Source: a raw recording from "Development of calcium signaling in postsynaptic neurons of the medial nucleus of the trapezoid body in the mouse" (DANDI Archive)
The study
The authors image calcium in MNTB neurons, auditory brainstem relay neurons each driven by a giant glutamatergic synapse (the calyx of Held), in slices from mice aged one day to three weeks. Hearing starts at about day 12. Transmitter receptor agonists or trains of electrical stimuli are given.

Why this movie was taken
It is one of many recordings made to compare receptor-driven calcium signals across ages. Here AMPA, an agonist of AMPA-type glutamate receptors, is applied to a slice from a female mouse at postnatal day 8. Application times and doses are not recorded. Left: widefield GCaMP fluorescence (brighter when calcium rises), fixed contrast, not corrected for bleaching. Right: change from the first 40 s, lightly smoothed and roughly corrected for bleaching by a linear trend; dark grey is no change, black -4.7%, white +14.1%. Motion is not corrected: paired light and dark edges suggest tissue movement, slowly darkening cells may be bleaching, and bands or uniform shifts may be optical. 100 frames, every second raw frame, about 6 s apart, 0 to 594.9 s; pixels binned 4x4. No scale; orientation may be rotated or mirrored. The recording was not chosen for its content and may be uneventful.

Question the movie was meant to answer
Does calcium in MNTB cells change during the AMPA recording at this age, and if so when, where and for how long?

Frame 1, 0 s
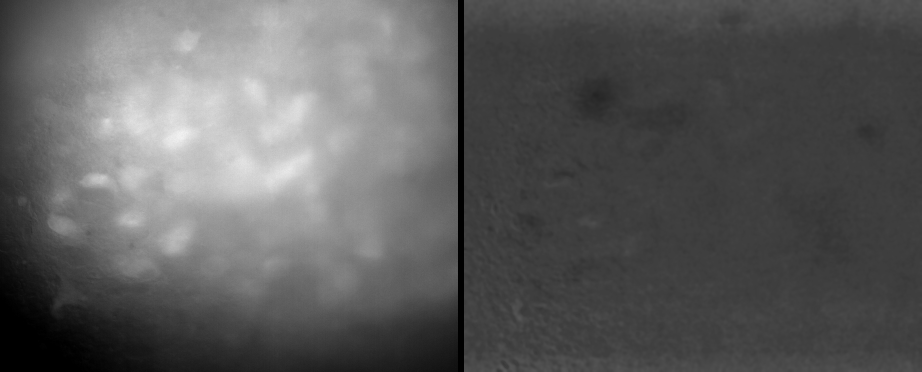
The slice holds principal neurons of the MNTB, compact relay cells that each receive one calyx of Held and send glycinergic inhibition to other auditory brainstem nuclei. Glutamate from the calyx opens AMPA receptors on the soma, and the depolarization drives precisely timed spikes. In other work, calcium enters these young cells through voltage-gated channels, NMDA receptors and AMPA receptors lacking GluA2, and pumps, exchangers and internal stores then clear it. Bath AMPA bypasses the calyx's release machinery and desensitizes many receptors, so the signal will report the balance between sustained entry and clearance. At P8, before hearing onset, synapse and calcium handling are still maturing.

The neurons now look close to rest. GCaMP marks several oval somata sharply near the slice's dim margin, while deeper or out-of-focus cells merge into a bright haze, so single-cell signals there will be mixed. The change map is nearly flat, with no group of cells raised together. A few soma-sized patches sit slightly below their own 40 s average, which could mean small spontaneous calcium fluctuations later in the baseline, though focus drift is also possible. The fine relief at the margin suggests slight tissue movement rather than calcium.

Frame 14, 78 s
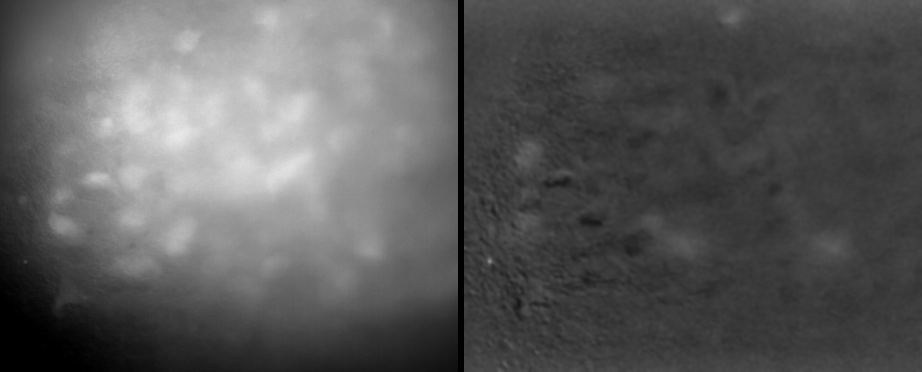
The MNTB population still shows no shared calcium rise through 78 s, so if AMPA has reached these cells it drives no detectable net entry across them. Four soma-sized patches, however, brighten by about 1.5 to 2% against their surroundings. Two deeper, blurred ones, including an isolated soma far from the slice margin, start between about 30 and 42 s, gain most of their rise by 54 s and then hold. The other two, near the margin and at the field's edge, climb steadily up to 78 s.

The fairly quick start in the deeper pair, with almost no tissue displacement at that moment, favours a small spontaneous calcium rise there over drift, though a focus change cannot be excluded. The steady pair follows the pace at which the tissue relief strengthens and the sharp superficial somata gain dark edges, so slow movement or focus drift explains it at least as well. The dark bands at 18 to 24 s and at 42 s are optical.

The low patch noted at 0 s fades by about 18 s and is faintly raised from 30 s onward, so slow drift now fits it better than a brief spontaneous calcium event.

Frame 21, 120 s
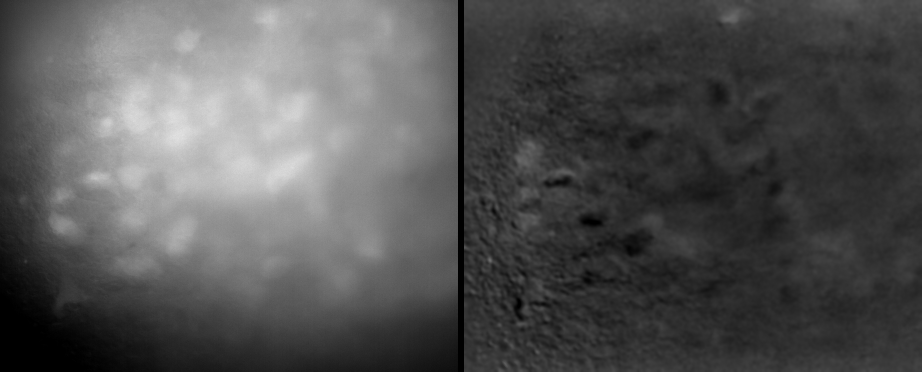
The MNTB population still shows no shared calcium rise through 120 s, so there is still no sign that AMPA is driving net entry across these neurons. If agonist has arrived, any influx stays within what clearance and the indicator's sensitivity can hide.

The few raised cells now part ways. The isolated soma far from the slice margin loses almost half of its excess over nearby tissue between 78 and 120 s, a slow return that suits a small spontaneous calcium rise being cleared. The other deeper patch keeps most of its excess and looks weaker mainly because the whole field drops by about 1%. The patches near the margin and at the field's edge go on brightening gradually, as one-way drift would do. Uneven tissue movement could produce this mix too, so none of the four is a secure calcium event.

Several central somata darken gradually as the relief at the margin grows. That pace suits bleaching imperfectly removed by a linear correction, plus movement, better than falling calcium. The bands at 84 and 102 s are optical.

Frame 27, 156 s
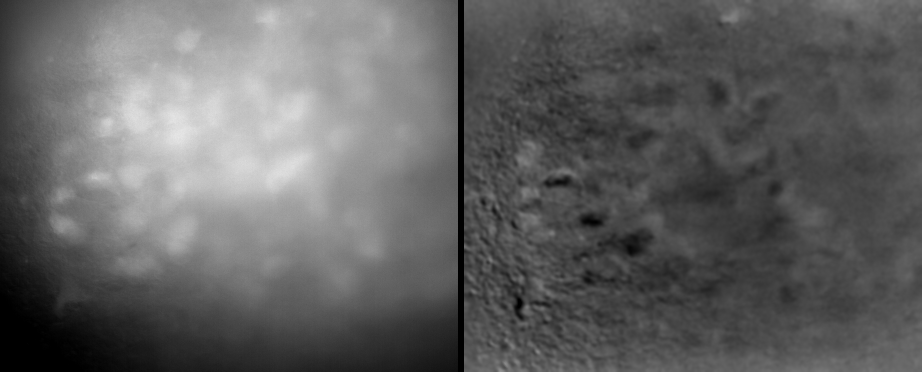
The MNTB slice is quiet until 144 s and then begins to brighten as a whole. By 156 s fluorescence stands roughly 1.5% above its level of half a minute earlier over most of the field, and up to about 3% in the dim, sparsely labelled lower edge. At this first stage the lift does not follow cells, so background light, bath level or out-of-focus neuropil may all contribute. Its timing nevertheless points to agonist wash-in: fluorescence also starts climbing at about 144 to 156 s in AMPA recordings from another mouse of this age and when NMDA is given to tissue from this same mouse. Arriving AMPA would depolarize many cells and processes together, and the sharp somata need not stand out from the haze yet.

One blurred, soma-sized patch among the deeper cells brightens slightly above its surroundings at 156 s. It may be a neuron in which calcium entry has begun to outpace clearance, but a single frame cannot settle it. The darkened central somata keep their shape and brighten only with their surroundings.

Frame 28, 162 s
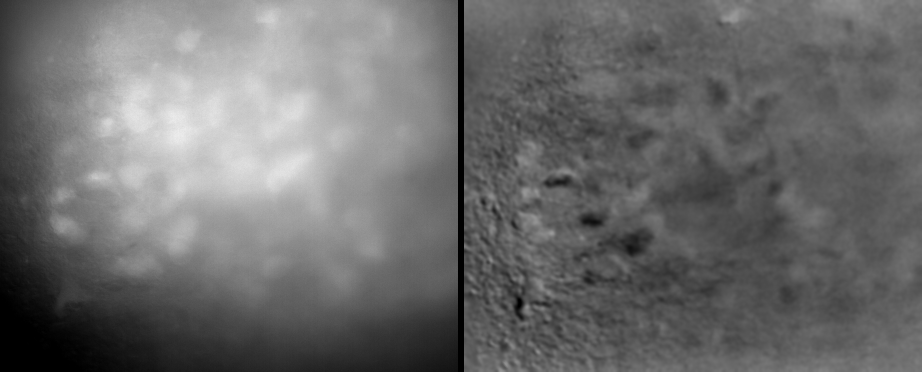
The MNTB tissue is now in a field-wide rise that is probably calcium. The lift that began at about 150 s has lasted three frames and reaches about 3% above the earlier level in every region, from the cell-rich centre to the margin, whereas the optical bands seen so far came and went within a frame or two. The gain since 156 s is larger in the labelled central and deep tissue than along the dim lower edge, the pattern expected once labelled cells and processes, not only background, begin to contribute.

Within the lift, several blurred patches between the darkened somata gain slightly more than the broad central shadow, and the deep patch picked out at 156 s is still visible. If AMPA is arriving, out-of-focus somata and dendrites are probably depolarizing and admitting calcium faster than they clear it, with scatter blurring their signals together. The darkened somata brighten only with their surroundings and keep their outlines, so bleaching or displacement still explains their deficit best.

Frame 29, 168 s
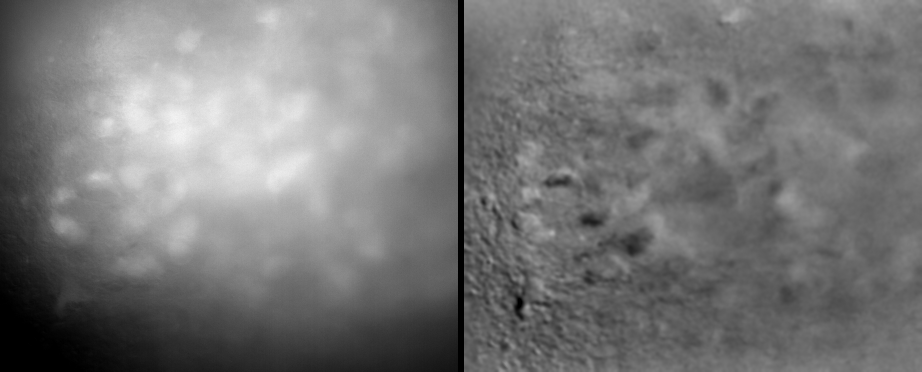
The MNTB population is now in a clear calcium rise, and it is becoming cell-patterned. GCaMP fluorescence has climbed at every frame since 150 s and by 168 s stands about 4% above its earlier level across the field, with about 5% in the centre and less along the lower edge. The gain is now greatest in the labelled central and deep tissue, and the tissue between the darkened somata gains more than the central shadow. The deep patch seen at 156 s blends into this rise, while a neighbouring soma-sized patch, about one cell nearer the centre, becomes well defined, and another blurred patch farther to the deep side also stands out.

A ramp over tens of seconds suits AMPA washing into the slice: receptors desensitize in part, but the remaining current holds the cells depolarized, and entry outruns clearance. Which route carries the calcium cannot be told here. The sharp superficial somata brighten only as much as the haze around them, so either they respond less or the deeper signal hides them.

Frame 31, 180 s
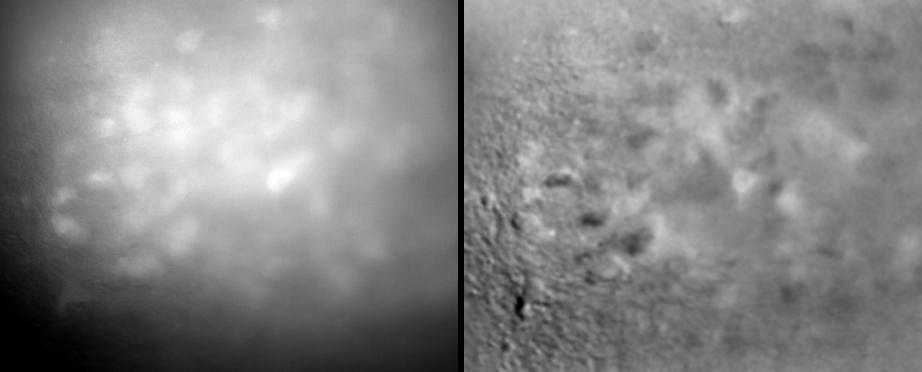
The whole MNTB response is steepening, and one neuron within it now gives the sharpest single-cell rise so far. The field climbs from about 4% above its earlier level at 168 s to about 6% at 180 s, and more in the cell-rich middle. In the central region, an already bright soma had been following its surroundings; between 168 and 174 s its excess over them nearly doubles, and it stays up at 180 s, with a short tapering extension that is probably a proximal process. The cell hardly moves as it brightens, so calcium entry fits far better than displacement. The step suggests that depolarization crossed a threshold, perhaps opening voltage-gated channels or starting spiking, on top of the shared ramp. AMPA is the likely trigger.

The deep patch prominent at 168 s keeps gaining. The tissue itself also starts to shift several times faster than before, the slice margin moving toward the cell-rich interior; agonist-driven cell swelling or a change in bath flow could do this, and it makes bright rims beside the superficial somata less trustworthy. The dark upper and lower edges at 174 s reverse by 180 s, so that part is optical. The superficial somata show no rise beyond their surroundings.

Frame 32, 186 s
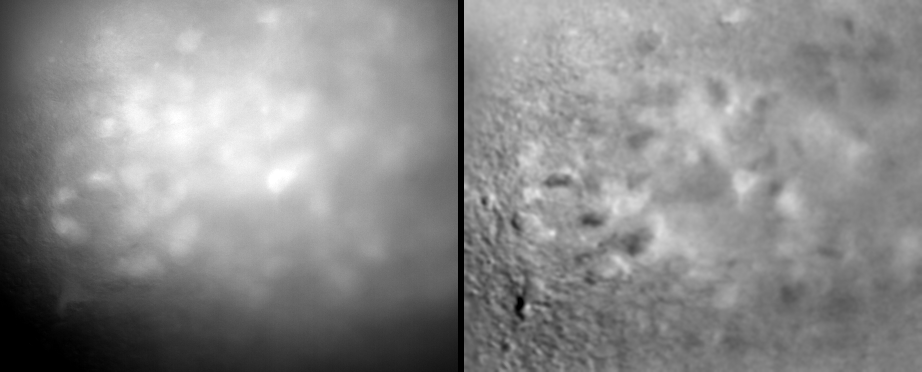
The MNTB response is a shared rise that is still climbing at 186 s, although more slowly: fluorescence now stands about 6.5% above its level before 150 s across the field. The cells are following one ramp with somewhat different delays, not joining it one at a time. The neuron that stepped up at 174 s keeps its full excess over the surrounding tissue, now for about 12 s. That is far longer than a single spike's calcium transient would be expected to last, so continuing entry, perhaps with slow clearance, is likely.

Other local sites gain on top of the ramp. A small spot toward the upper centre, another just above the central shadow and a faint soma-sized patch toward the lower edge all brighten relative to their neighbours; the spots could be parts of neurons or processes. The deep patch next to the responding neuron rises with the field.

This suits bath AMPA holding many cells depolarized at once, with differences in agonist access, thresholds and clearance setting their exact timing. The superficial somata brighten only with the haze over them.

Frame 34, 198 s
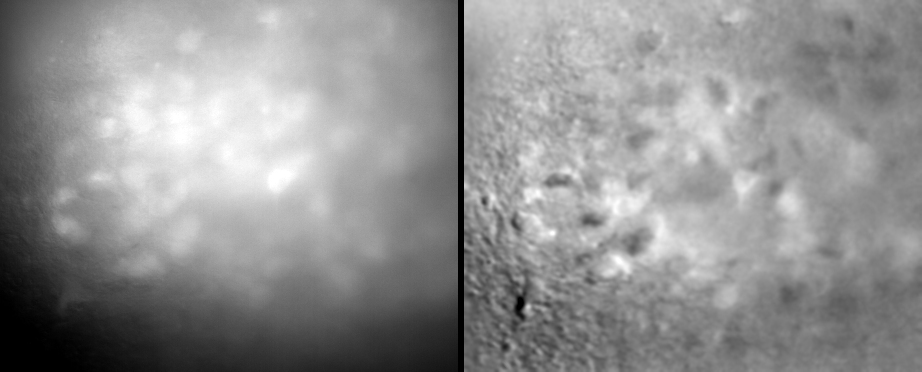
The MNTB response is reaching its peak. By 198 s fluorescence stands about 7.5% above its level before 150 s across the field, with the strongest cell-rich sites above 11%, and almost the whole labelled area has taken part. The upper and upper-deep tissue has already flattened, while the lower central tissue is still climbing. AMPA-driven entry and clearance are therefore coming into balance at slightly different times in different places, as uneven agonist access or cell properties would produce.

The neuron that stepped up at 174 s holds its excess over nearby tissue for about 24 s, a plateau that needs sustained entry. The small spot above the central shadow has roughly doubled its own excess and shows in the GCaMP image itself, so it is probably a real response in part of a soma or a process. The faint patch toward the lower edge and the cell below the largest darkened soma also gain faster than their surroundings. Their outlines brighten even when their slow movement is followed, which favours calcium over displacement there. The central shadow brightens with the field.

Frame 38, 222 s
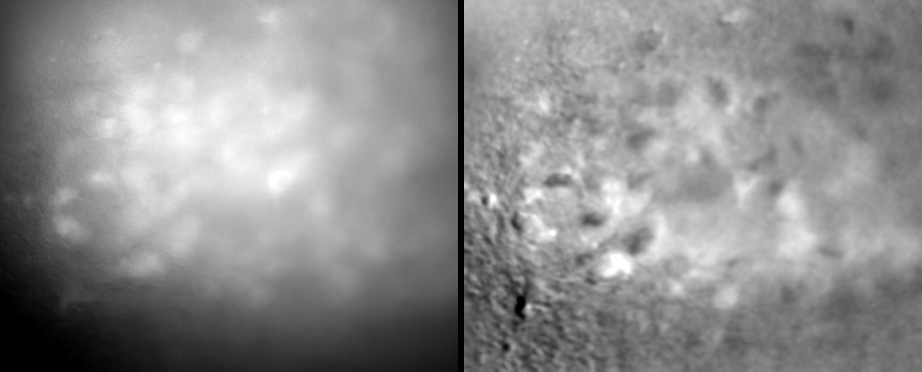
The MNTB response crests and just begins to turn. Averaged over the field, fluorescence holds its peak from 198 to about 210 s and has slipped slightly by 222 s, so for most cells clearance now matches or edges ahead of AMPA-driven entry. The lower central and deep tissue lags behind: there a second soma-sized patch beside the prominent deep one keeps climbing to 222 s, and so does the cell below the largest darkened soma, which stands out in the GCaMP image. Both brighten even when their slow movement is followed, so calcium entry probably still exceeds clearance in them.

The neuron that stepped up at 174 s keeps nearly all of its excess after about 48 s, and the small spot above the central shadow also holds. Such persistence argues against a brief burst and for maintained depolarization, as a steady, incompletely desensitizing AMPA receptor current would give. Delayed sites may see agonist later or clear calcium more slowly.

New bright spots at the slice margin sit in strengthening relief, as the margin keeps shifting inward, and are more likely movement.

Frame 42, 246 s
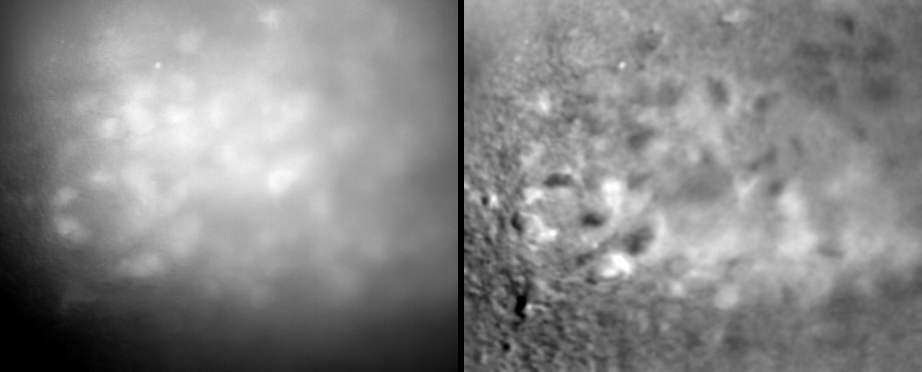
The MNTB response is now declining. Between 222 and 246 s the field loses about 1% of fluorescence, roughly an eighth of its rise, several times more than the bleaching seen before 150 s would take in this time. Clearance has therefore probably moved ahead of entry, as receptors desensitize, calcium channels inactivate or agonist washes out; these cannot be separated here.

The fall is shared, and the responding cells keep most of their extra signal over it. The neuron that stepped up at 174 s still holds about nine tenths of its peak brightness over nearby tissue after some 72 s. The deep patches and the cell below the largest darkened soma stay near their own highest contrast. These late or strong responders probably still admit calcium almost as fast as they remove it.

One patch among the darkened somata instead keeps gaining contrast while the field falls, and its dark neighbours deepen, so tissue movement is more likely there than continued calcium entry. The tiny punctum that brightens from 234 s is too small to be a soma and is probably not a neuronal response.

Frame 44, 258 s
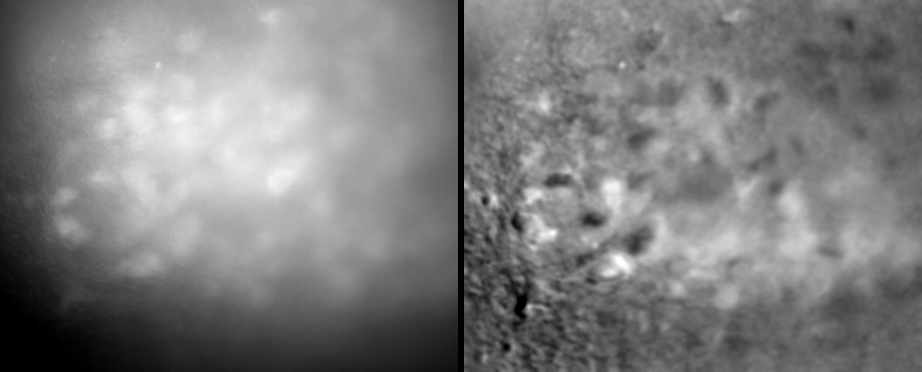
The MNTB tissue is coming down from its peak faster than before, with no sign of a second rise. From 246 to 258 s the field loses about 1% of fluorescence, around five times what the earlier bleaching would take in 12 s. The brightest responding areas fall somewhat more than the dim ones, as calcium clearance outpacing entry would give, but sparsely labelled tissue also darkens, so part of this step is probably a change in light.

The deep patches, the faint patch toward the lower edge and the cell below the largest darkened soma all dim with the field while keeping most of their excess over nearby tissue. In that last cell the excess is now shrinking slightly, as expected for calcium being cleared. The patch among the darkened somata still holds its contrast beside dark neighbours, so its brightness probably comes largely from displacement, which would not decay. The slow, shared course of the fall suits receptor desensitization or gradual washout better than a sudden end of depolarization.

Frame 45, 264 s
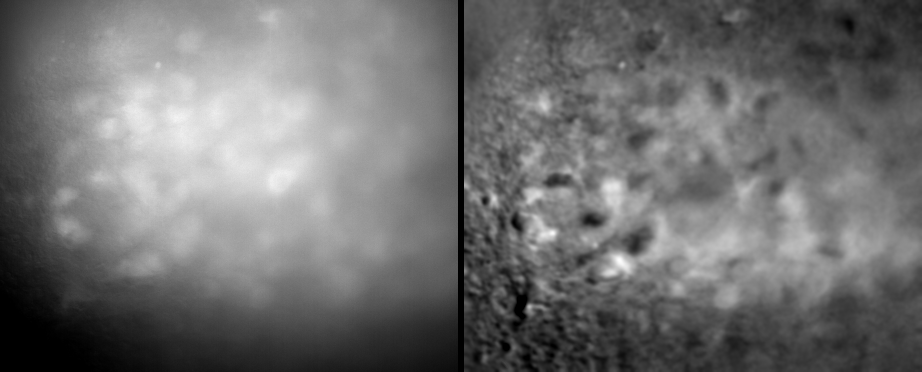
The MNTB response continues to fall within these 6 s, although most of what changes at 264 s is optical. The upper and lower edges darken sharply, following no cell outlines, as at 174 s. The cell-rich middle also drops by nearly 1%, so it is not level. Calcium clearance may account for part of that, but a fall this quick and this evenly shared must be mixed with the same change in light.

No neuron joins, and none recovers separately. The deep patches, the faint patch toward the lower edge, the neuron that stepped up at 174 s and the cell below the largest darkened soma keep about the same contrast against the tissue around them. Their own calcium has therefore hardly changed over this one frame, which is too short to judge a decline lasting minutes. The darkened superficial somata and their bright neighbours stay fixed.

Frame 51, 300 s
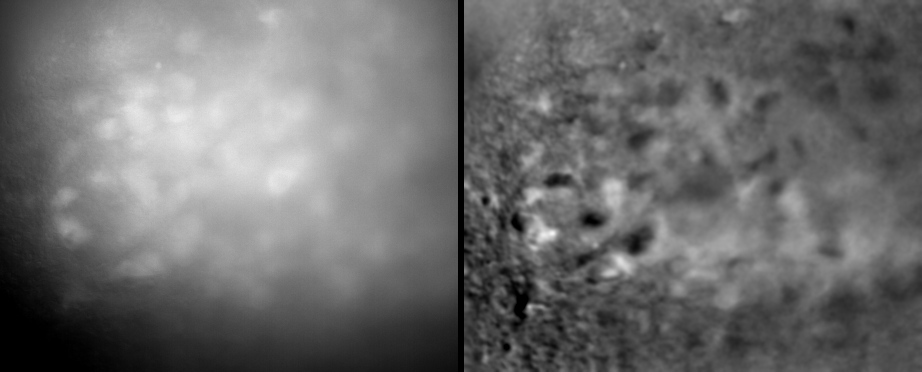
The MNTB response is subsiding slowly, with clearance ahead of calcium entry. The edges recover by 270 s, yet the cell-rich tissue stays lower and keeps falling. By 294 s the field has lost roughly half of its peak rise, about 90 s after the crest. Washout, receptor desensitization or calcium-channel inactivation could each reduce entry, and pumps and exchangers would then lower calcium gradually.

Recovery is far from complete. The deep patches and the neuron that stepped up at 174 s remain clearly raised, the latter after more than two minutes, with most of its excess over nearby tissue still present. The cell below the largest darkened soma and the second deep patch lose excess steadily, so a real calcium signal is probably being cleared there, whereas the patch among the darkened somata does not decay, making displacement more likely for it. At 300 s the whole field drops by nearly another 1% in one frame, sparsely labelled tissue included, so that step is partly optical. No new neuron joins.

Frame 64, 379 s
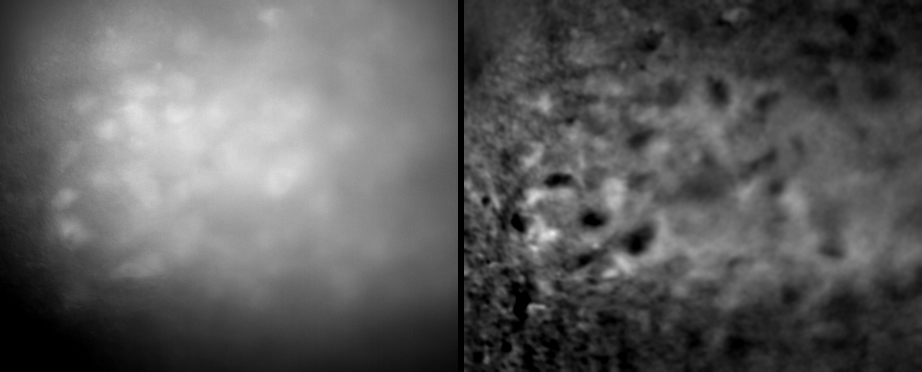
The MNTB response wanes slowly from 300 to 379 s and is still not over. At about 355 s roughly a third of the peak rise remains on the change map. Even the uncorrected fluorescence, which bleaching can only lower, is still above its level just before the response. Some calcium elevation has therefore probably lasted more than three minutes, a pace that suits a small residual AMPA current or slow washout, with pumps and exchangers working against it.

The local signals fade at different rates. The faint patch toward the lower edge and the prominent deep patch return to about their earlier contrast, the second deep patch loses more, and the cell below the largest darkened soma dims further. The neuron that stepped up at 174 s keeps about half of its extra brightness. Only the patch among the darkened somata shows no decay, which further favours displacement there. No neuron joins. The abrupt darkening of the upper and lower edges at 379 s ignores cell outlines, as at 174 and 264 s, and is optical.

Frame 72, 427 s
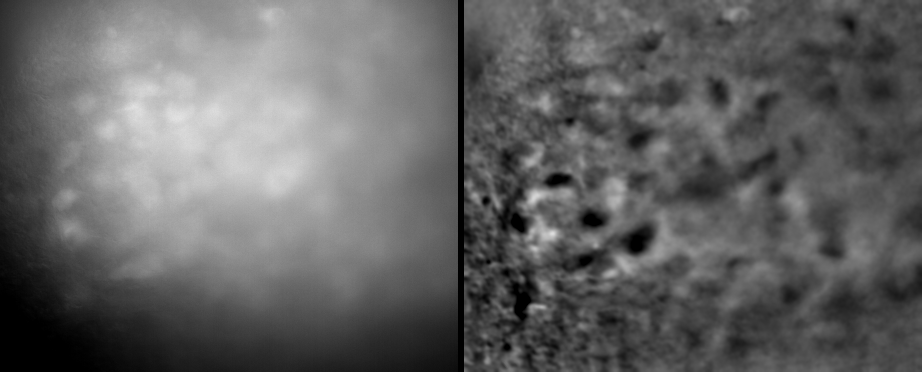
The MNTB neurons show no new event from 379 to 427 s, and the earlier response is in a slow tail. No cell steps up or fluctuates on its own. The field keeps drifting down by a small amount, about as fast as it bleached before the response, so the remaining change cannot be divided between calcium clearance and fading. The map's own bleaching correction brings most regions close to zero by the end of the recording, which could hide a small, lasting calcium load.

Single cells tell a little more. The cell below the largest darkened soma has by now returned to about its earlier contrast against nearby tissue, so its calcium has probably recovered. The neuron that stepped up at 174 s still exceeds its surroundings more than it did before AMPA, so its recovery looks slower, unless focus has changed. The patch among the darkened somata keeps its contrast, again as displacement would. The edge darkening at 379 s is gone by 385 s, confirming that it was optical.

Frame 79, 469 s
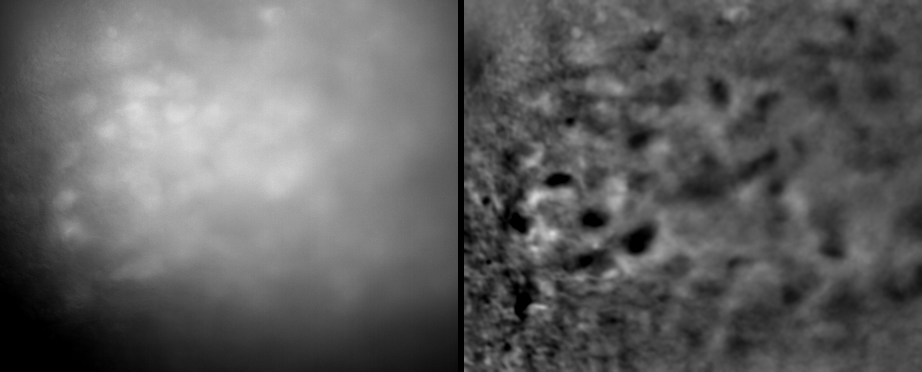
The MNTB neurons stay without new events from 427 to 469 s. No soma steps up or fluctuates on its own, so there is no sign of renewed AMPA-driven calcium entry or of spontaneous events large enough for GCaMP to report at this sampling. The field goes on sinking slowly and evenly, which suits bleaching with perhaps the last of the calcium tail; whether cells have reached their resting level cannot be read from it.

The patch among the darkened somata keeps its contrast, further favouring displacement over calcium still being cleared. The weak contrast left in the deep patch shrinks only slightly, and with focus softening over these minutes that may be optical. The darkened somata are close to the darkest level the map can show, so their apparent constancy says little about their calcium. The upper and lower edges darken at 463 s and largely recover by 469 s, ignoring cell outlines, so this is again optical.

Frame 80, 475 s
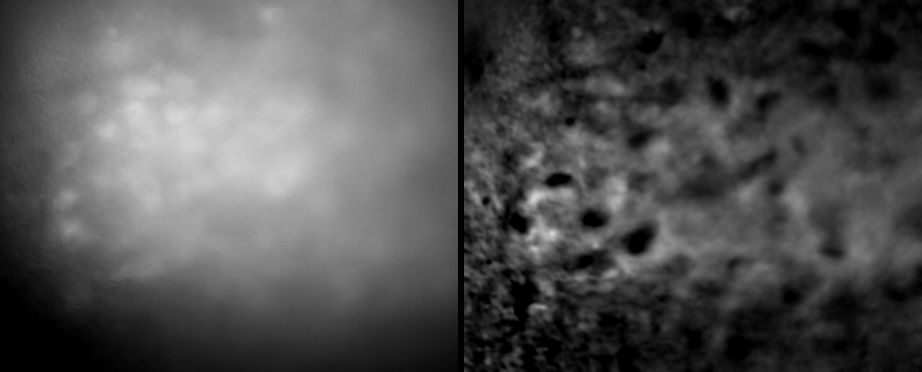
The MNTB neurons stay quiet from 469 to 475 s: no soma steps up, fades or changes contrast against its immediate neighbours, so there is no sign of calcium entry restarting or of a cell clearing a leftover load. The patch among the darkened somata, the weak trace of the deep pair and the dark somata all keep their shapes.

The upper and lower edges darken again, more strongly than at 463 s, while the cell-rich middle stays nearly level. Calcium would not be expected to fall within 6 s across cells and sparsely labelled tissue alike, so this is optical. It also shows how this artefact differs from the AMPA response: it dims the edges for a single frame and leaves the middle alone, whereas the rise from 150 s lifted edges and middle together, built over about 50 s and took minutes to fade.

